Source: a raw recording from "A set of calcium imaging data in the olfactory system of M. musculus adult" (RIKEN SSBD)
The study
In vivo two-photon GCaMP imaging of adult mouse olfactory sensory neurons and mitral/tufted (M/T) cells, comparing activity during different nasal airflows and odor dilutions.

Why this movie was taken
It is one of many recordings in that comparison, not chosen for what it shows. It films M/T cells in the olfactory bulb (dendrites in glomeruli, inferred); GCaMP variant and genotype are not given. Odor: amyl acetate 1:10000; airflow: one artificial sniff per 0.6 s (both inferred). Odor onset, about 48 s, is inferred, not recorded; it is the first of six presentations. Both panels show the same 509 x 24 µm strip (0.66 µm per pixel, enlarged 3x). Top: fluorescence in gray, lightly smoothed. Bottom: blurred dF/F against the 41-46 s mean: black no change, red to yellow to white increase, blue to cyan decrease. Frames are 0.106 s apart, each the mean of 3 scans, covering 41.0-60.8 s of 315 s. Motion and bleaching are uncorrected; there is no breathing trace.

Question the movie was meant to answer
Does M/T-cell fluorescence change with this odor under periodic airflow, and if so where and when?

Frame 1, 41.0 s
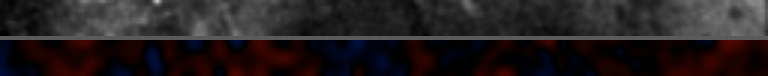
The strip crosses the olfactory bulb of an adult mouse, where mitral and tufted cells, the bulb's output neurons, carry GCaMP. In the mouse, sensory neurons expressing the same odorant receptor send their axons to the same few glomeruli, release glutamate there and excite the apical tuft dendrites of M/T cells. Calcium entering through glutamate receptors and voltage-gated channels brightens GCaMP, while periglomerular, short-axon and granule cells shape or suppress that output. Airflow also matters: each artificial sniff delivers odor as a pulse and can stimulate mechanosensitive sensory neurons, so even clean air may drive some M/T activity. The experiment will ask which of these territories respond when dilute amyl acetate joins the pulsed air, probably near 48 s.

At this point, about 7 s earlier, the M/T cells are at rest. Two broad regions of brighter, finely textured neuropil, probably glomerular dendrites, are separated by a dimmer stretch; this resting brightness reflects indicator level and dendrite density as much as calcium. The small dark spots within the bright tissue could be unlabelled cell bodies or vessels. The change map holds only weak, scattered rises and falls that fill no glomerulus-sized territory, consistent with noise, slight motion or small spontaneous or sniff-driven fluctuations, which one frame cannot separate.

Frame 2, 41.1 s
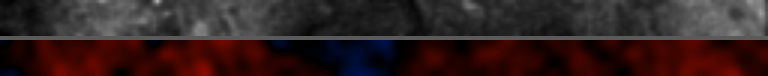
M/T-cell fluorescence rises weakly and almost together across both bright neuropil regions, while part of the dim stretch between them falls slightly. This is still about 7 s before the inferred odor onset, so amyl acetate is an unlikely cause. One artificial sniff could briefly excite many glomeruli at once, through mechanosensitive sensory neurons or residual odor, and the M/T tufts would share that drive. GCaMP can begin to brighten within about 0.1 s, so the speed does not rule this out.

Tissue movement is at least as plausible: the fine texture has changed too, with a dark, vessel-like line now sharper in the dim stretch, suggesting a slight shift of the imaged plane. The dip there therefore need not mean inhibition. No single glomerulus-sized territory stands out, and one step is no more than baseline flicker. A sniff-driven signal should return about every 0.6 s, or roughly six frames.

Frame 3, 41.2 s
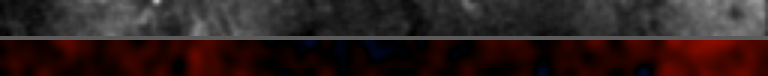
The M/T territories are no longer moving together: the dark-spot territory is still climbing, to about 11% above its mean, while the weak rise in the other bright region has roughly halved and the dip in the dim stretch has gone. If one sniff drives both regions, they may simply run slightly out of step, because sensory input and local circuits can give each glomerulus its own delay.

The quick fade does not rule out calcium. GCaMP6f fluorescence decays in roughly 150 ms in vivo (cited in PMC7378796), so a change of a few percent can shrink within about 0.1 s, although the variant used here is unknown. Tissue drifting through the imaged plane could look the same.

The remaining rise spans roughly 80 µm before the strip cuts it off, about the width of a mouse glomerulus (median effective diameter 78 µm, PMC12686850), as expected if M/T tufts sharing one glomerulus brighten together through spontaneous or airflow-driven input. Amyl acetate is an unlikely cause, nearly 7 s before its inferred onset.

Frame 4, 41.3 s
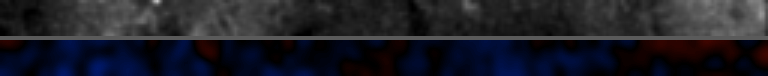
The M/T cells show no lasting activation: the weak rise is ending everywhere, and the other bright region and much of the dim stretch have slipped just below baseline while the dark-spot territory, last to peak, is still slightly above it. Two explanations remain. The signal could be the falling phase of a small sniff-driven response, with calcium being cleared from the tufts and the dark-spot glomerulus lagging by a fraction of the cycle. Or the tissue could have shifted through the imaged plane; the dark spot has blurred a little and the vessel-like line has changed in sharpness.

The dip spans bright neuropil and dim tissue alike, so inhibition by periglomerular or granule cells would have to act nearly everywhere at once; it is a poor explanation unless airflow had first raised calcium across the field. Less than one 0.6 s cycle has passed, so whether the change repeats cannot yet be judged.

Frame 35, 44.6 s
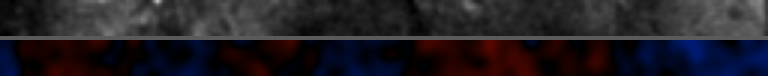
The M/T field has been fluctuating in step with the artificial sniff: since 41.3 s all three bright territories have risen and fallen about every 0.6 s, by roughly 6-9% either side of their mean, with no build-up from cycle to cycle. The dark-spot territory runs about 0.04 s behind the others, so at 44.6 s, as the next rise begins, it is still below baseline while the dim stretch beyond the vessel-like line is already above. The dim stretch next to the middle territory moves almost oppositely, and more weakly.

Such a regular rhythm is not random noise. Airflow probably drives it, either through mechanosensitive sensory neurons, which in other work respond to airflow in about half of glomeruli (PMC13116878), or by moving the bulb very slightly in and out of focus. Heartbeat and free breathing are less likely, because a continuous-airflow recording of the same field lacks the rhythm. Opposite phases could suggest inhibition between regions, or differently labelled layers crossing the plane.

No territory holds a lasting calcium signal, so an odor response must exceed this cycle.

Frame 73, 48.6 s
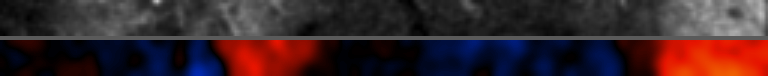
M/T cells now switch on in two separate territories, probably two glomeruli whose sensory neurons detect amyl acetate. Tissue around the round dark spot and part of the other bright region kept to their small 0.6 s rhythm until about 48.5 s, then both brightened within roughly 0.1 s, the dark-spot territory more strongly (about +34% against +20%). Each spans about 70 µm, though the strip cuts one off. This probably reflects synchronous glutamate release onto apical tufts as the first odor-laden sniff arrives, about 0.6 s after the inferred onset.

Movement explains this poorly: the rise is several times the earlier rhythm, has sharp borders and so far leaves neighbouring bright neuropil unchanged. The dark-spot patch now behaves as one functional unit. Dips beside the responders are no deeper than the trough of the sniff rhythm due at this time, so lateral inhibition is not shown. Persistence or repetition with later sniffs would strengthen the odor link.

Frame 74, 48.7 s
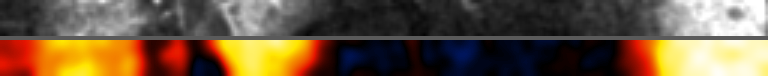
M/T cells in a third territory join the response about 0.1 s after the first two, so at this sampling the glomeruli do not start in step. The bright neuropil beyond the middle responder was at baseline at 48.6 s and is now strongly raised, by about 60% across some 70 µm, with a weaker rise reaching the strip's end. Both earlier responders have climbed steeply, and the dark-spot territory remains strongest, near +130%.

Sensory neurons with lower sensitivity to amyl acetate could reach threshold later as odor builds within a sniff; slower local excitation, for example through external tufted cells, is another possibility. One onset, with a delay of a single sampling interval, cannot separate these.

The dim stretch stays near baseline, perhaps because it holds few labelled tufts. Its small dips have not deepened as excitation grew, so lateral inhibition is still not shown.

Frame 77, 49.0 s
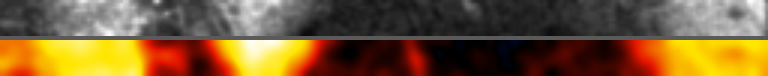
The first odor-driven burst is passing its peak, and the M/T territories do so at slightly different times. The dark-spot territory tops out near 48.8 s and by 49.0 s has lost half its signal. The late-starting third territory caught up steeply, peaked at 48.8-48.9 s and has lost about a third, while the early-starting middle one peaked near 48.9 s and is still close to its maximum. Peak order therefore does not follow onset order, so a sensitivity threshold alone explains the timing poorly; each glomerulus probably has its own balance of sensory input and local inhibition.

The decline begins within one 0.6 s cycle, as expected if glutamate release wanes after the odor pulse. Periglomerular feedback inhibition could hasten it; defocus is unlikely, since the dark spot keeps its contrast.

The small dips in the dim stretch have given way to a weak rise, clearest beside the middle territory. The dark vessel-like line has meanwhile filled in as a narrow bright streak since 48.8 s; it may hold a fine odor-responsive dendrite, though a shifting vessel edge could mimic it.

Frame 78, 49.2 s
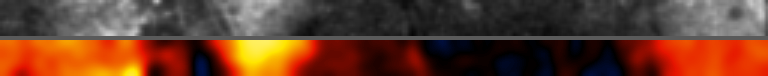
The M/T cells are coming down from their first odor burst in all three territories, at different rates. In about 0.2 s the dark-spot territory, first to peak, has fallen from about +120% to +38% and the late-starting one to about +50%, while the middle one stays strongest near +63%. Glutamate release probably wanes between odor pulses, so less calcium enters the tufts while pumps and exchangers clear the rest. Longer-lasting sensory input or weaker feedback inhibition could sustain the middle glomerulus.

A second sniff-driven rise is due about now, 0.6 s after the first onset, but none is visible yet, so sniff-locking remains untested.

The two parts of the dim stretch differ. The part beside the middle territory keeps rising, to about +10%, more than it reached at rest and about 0.2 s after the middle burst peaked; later-firing dendrites or slow local excitation could do this, as could light spreading from the glomerulus, though that should not lag. The part beyond the vessel-like line is back at baseline. The streak along that line persists, slightly dimmer.

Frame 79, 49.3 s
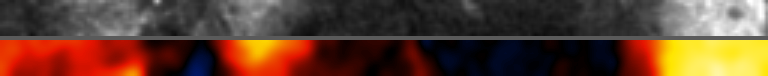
M/T cells in the dark-spot territory fire a second burst while the other two territories are still coming down. Within about 0.1 s their signal leaps from +38% to nearly +100%, filling the same sharply bordered patch as before. The dark spot stays in place, so movement is a poor explanation. This onset follows the first by about 0.64 s, which at this sampling matches the 0.6 s artificial sniff: a second odor pulse probably triggered fresh glutamate release onto these tufts. It is the first support for sniff-locking, though one repeat cannot exclude pulsing of the odor itself or a burst generated within the bulb.

The middle territory started with this one on the first sniff but now keeps fading, as does the late starter. Their new input may be delayed, weakened by feedback inhibition or sensory adaptation, or still masked by the falling calcium of the first burst; the next few tenths of a second should help tell. The dim stretch beyond the vessel-like line is at baseline, so lateral inhibition is still not shown.

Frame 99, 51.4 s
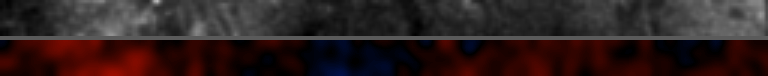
The M/T cells have completed two bursts and gone quiet. After 49.3 s the dark-spot territory climbed back to about its first peak, at least +145%, by 49.4 s. The late-starting territory then rose again from about +26% to +54% at 49.5 s, and the middle one only paused in its decline, near +43%. So every territory followed the second sniff, but the dark-spot glomerulus repeated in full while the others were much weaker, perhaps through adaptation or feedback inhibition. All fell below +25% by 49.8 s, the middle one lingering until about 50.2 s. No third burst came although airflow should have continued: odor may have stopped, or drive may have adapted.

The dark-spot territory then stayed below baseline until about 51.3 s, lowest near -18% at 50.4 s, while the 0.6 s rhythm resumed around this lowered level. The strip-wide dip at 51.1 s is one trough of that rhythm. Feedback inhibition or reduced resting input after strong excitation could cause the longer deficit; the middle territory and the dim stretch beyond the line show little of it, so a general focus shift explains it less well. The late starter's weak rise now is a rhythm crest.

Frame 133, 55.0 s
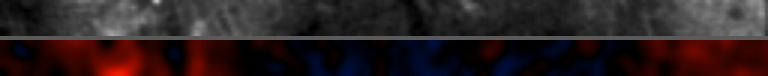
The M/T cells remain without an odor-sized response: about six further artificial sniffs bring only the small 0.6 s rhythm, so odor drive has ended or stays suppressed. The dip at 54.7 s, deepest in the dark-spot territory, and its recovery to a weak rise by 54.9-55.0 s are one trough and crest of that cycle, with this territory slightly behind the rest.

The resting levels under the rhythm have separated. Averaged over whole cycles, the dark-spot territory stays about 4-7% below its earlier baseline, while the late-starting territory runs about 6-9% above it from 52 to 54.5 s, with a small patch at its edge raised even through the troughs. The middle territory is near baseline. Prolonged suppression in one glomerulus and lingering dendritic calcium in another could explain this. Slow focal drift is also possible, although opposite shifts in the same two territories also follow the odor in a continuous-airflow recording of this field, which makes a chance drift less likely.

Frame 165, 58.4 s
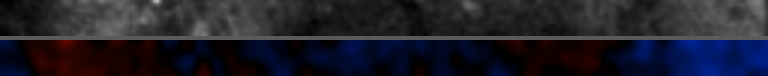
The M/T cells remain without an odor response: about 10 s after the inferred onset, the territories still follow only the 0.6 s rhythm and none comes near the size of its earlier burst.

The dark-spot territory is now about 10% below baseline, after a strip-wide dip at 58.2-58.3 s from which most other tissue has recovered. This is a phase difference rather than a new event: the territory normally runs about 0.04-0.05 s behind, and it returns to near baseline at each crest, as at 57.9 s. The dark spot looks less distinct at this moment, but its contrast does not follow the rhythm, so blur gives little support for a focal shift. A glomerulus-specific delay in airflow-driven input would produce such a lag; uneven tissue motion could too.

The late-starting territory's raised level has faded to about 2-5% above baseline, as expected if residual calcium or a slow drift is waning. The dark-spot territory's cycle average is still slightly low, so some loss of resting calcium, bleaching or drift may add to its troughs.

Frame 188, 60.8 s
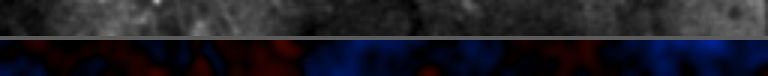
The M/T cells end this stretch without another odor-sized response, about 12 s after the inferred onset, and with the 0.6 s rhythm still running. The dark-spot territory reached a weak crest at 60.4 s, nearly the whole strip dipped at 60.6-60.7 s, and by 60.8 s the middle and late-starting territories are back at a weak, patchy rise while the dark-spot territory again trails slightly below baseline.

The same dip, rebound and lag have come with every sniff, before and after the odor, so they are neither an after-effect of the odor nor random movement. Mechanosensitive input reaching each glomerulus with its own delay would fit; small airflow-linked motion remains possible. The dark-spot territory's average stays a few percent low, which bleaching or drift could explain this late.

Overall, three territories showed a transient response shortly after 48 s, with a full repeat burst in one and weaker repeats in the other two, as sniff-locked or pulsed odor input would produce. Later presentations would have to test whether the same territories and timing recur.

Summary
Mitral and tufted (M/T) cells receive glutamate from odorant-receptor-specific sensory axons in glomeruli. Their activity admits calcium and brightens GCaMP, while local interneurons shape the output.

From 41.0 to 48.5 s the M/T territories only rose and fell by about 6-9% every 0.6 s, the artificial-sniff period. At 48.6 s two territories, probably glomeruli, brightened together, and a third joined at 48.7 s. The dark-spot territory peaked near 48.8 s (about +145%, close to the display limit), the late starter at 48.8-48.9 s (+129%) and the middle one near 48.9 s (+102%).

All three then followed a second burst: the dark-spot territory fully, from 49.3 s, the late starter weakly (+54%), the middle one as a shoulder (+43%). The response was over by about 49.8 s, slightly later in the middle territory. No further burst came by 60.8 s, while the small rhythm continued.

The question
Largely answered for this presentation. M/T fluorescence clearly rises in three territories roughly 70 µm wide, starting about 0.6 s after the inferred odor onset, as two bursts over about 1.2 s. The dim stretch changes little, except for a delayed rise of about 10% beside the middle territory. The bursts far exceed the earlier rhythm and stay in place, so movement alone is a poor explanation.

Attribution to amyl acetate is likely: the same three territories respond in a continuous-airflow recording of this field. It is unproven, because onset is inferred and there is no odor-free trial. Two bursts about 0.6 s apart also occur under continuous airflow, so they may reflect pulsed odor or bulb circuits rather than sniffs. Odor-evoked suppression is suggested, not established.

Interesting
1. The 0.6 s rhythm fills nearly the whole strip and is absent under continuous airflow, so airflow causes it; free breathing or heartbeat is unlikely. The sniff period was itself partly inferred from such signals. Mechanosensory drive or tiny focal motion could produce it. In the dim tissue beyond the vessel-like line it almost disappears during the bursts, which motion alone would not predict. Test with recorded airflow, a calcium-insensitive label and sensory-input block.

2. In the dark-spot territory the odor bursts come about 0.14 s earlier in the sniff cycle than its resting rhythm; the others barely shift. Odor may change timing as well as strength. Only two cycles were seen. Mitral cells are known to advance their phase with odor, more than tufted cells (PMC7378796). Test with faster imaging and more presentations.

3. After the bursts the dark-spot territory averages about 10% low for about 1 s and recovers slowly; a similar deficit follows the odor under continuous airflow. Post-burst suppression is now plausible, with moderate confidence. In other work M/T suppression mostly mirrored reduced glutamate input (PMC8059884). Test with simultaneous glutamate imaging and GABA-receptor block.

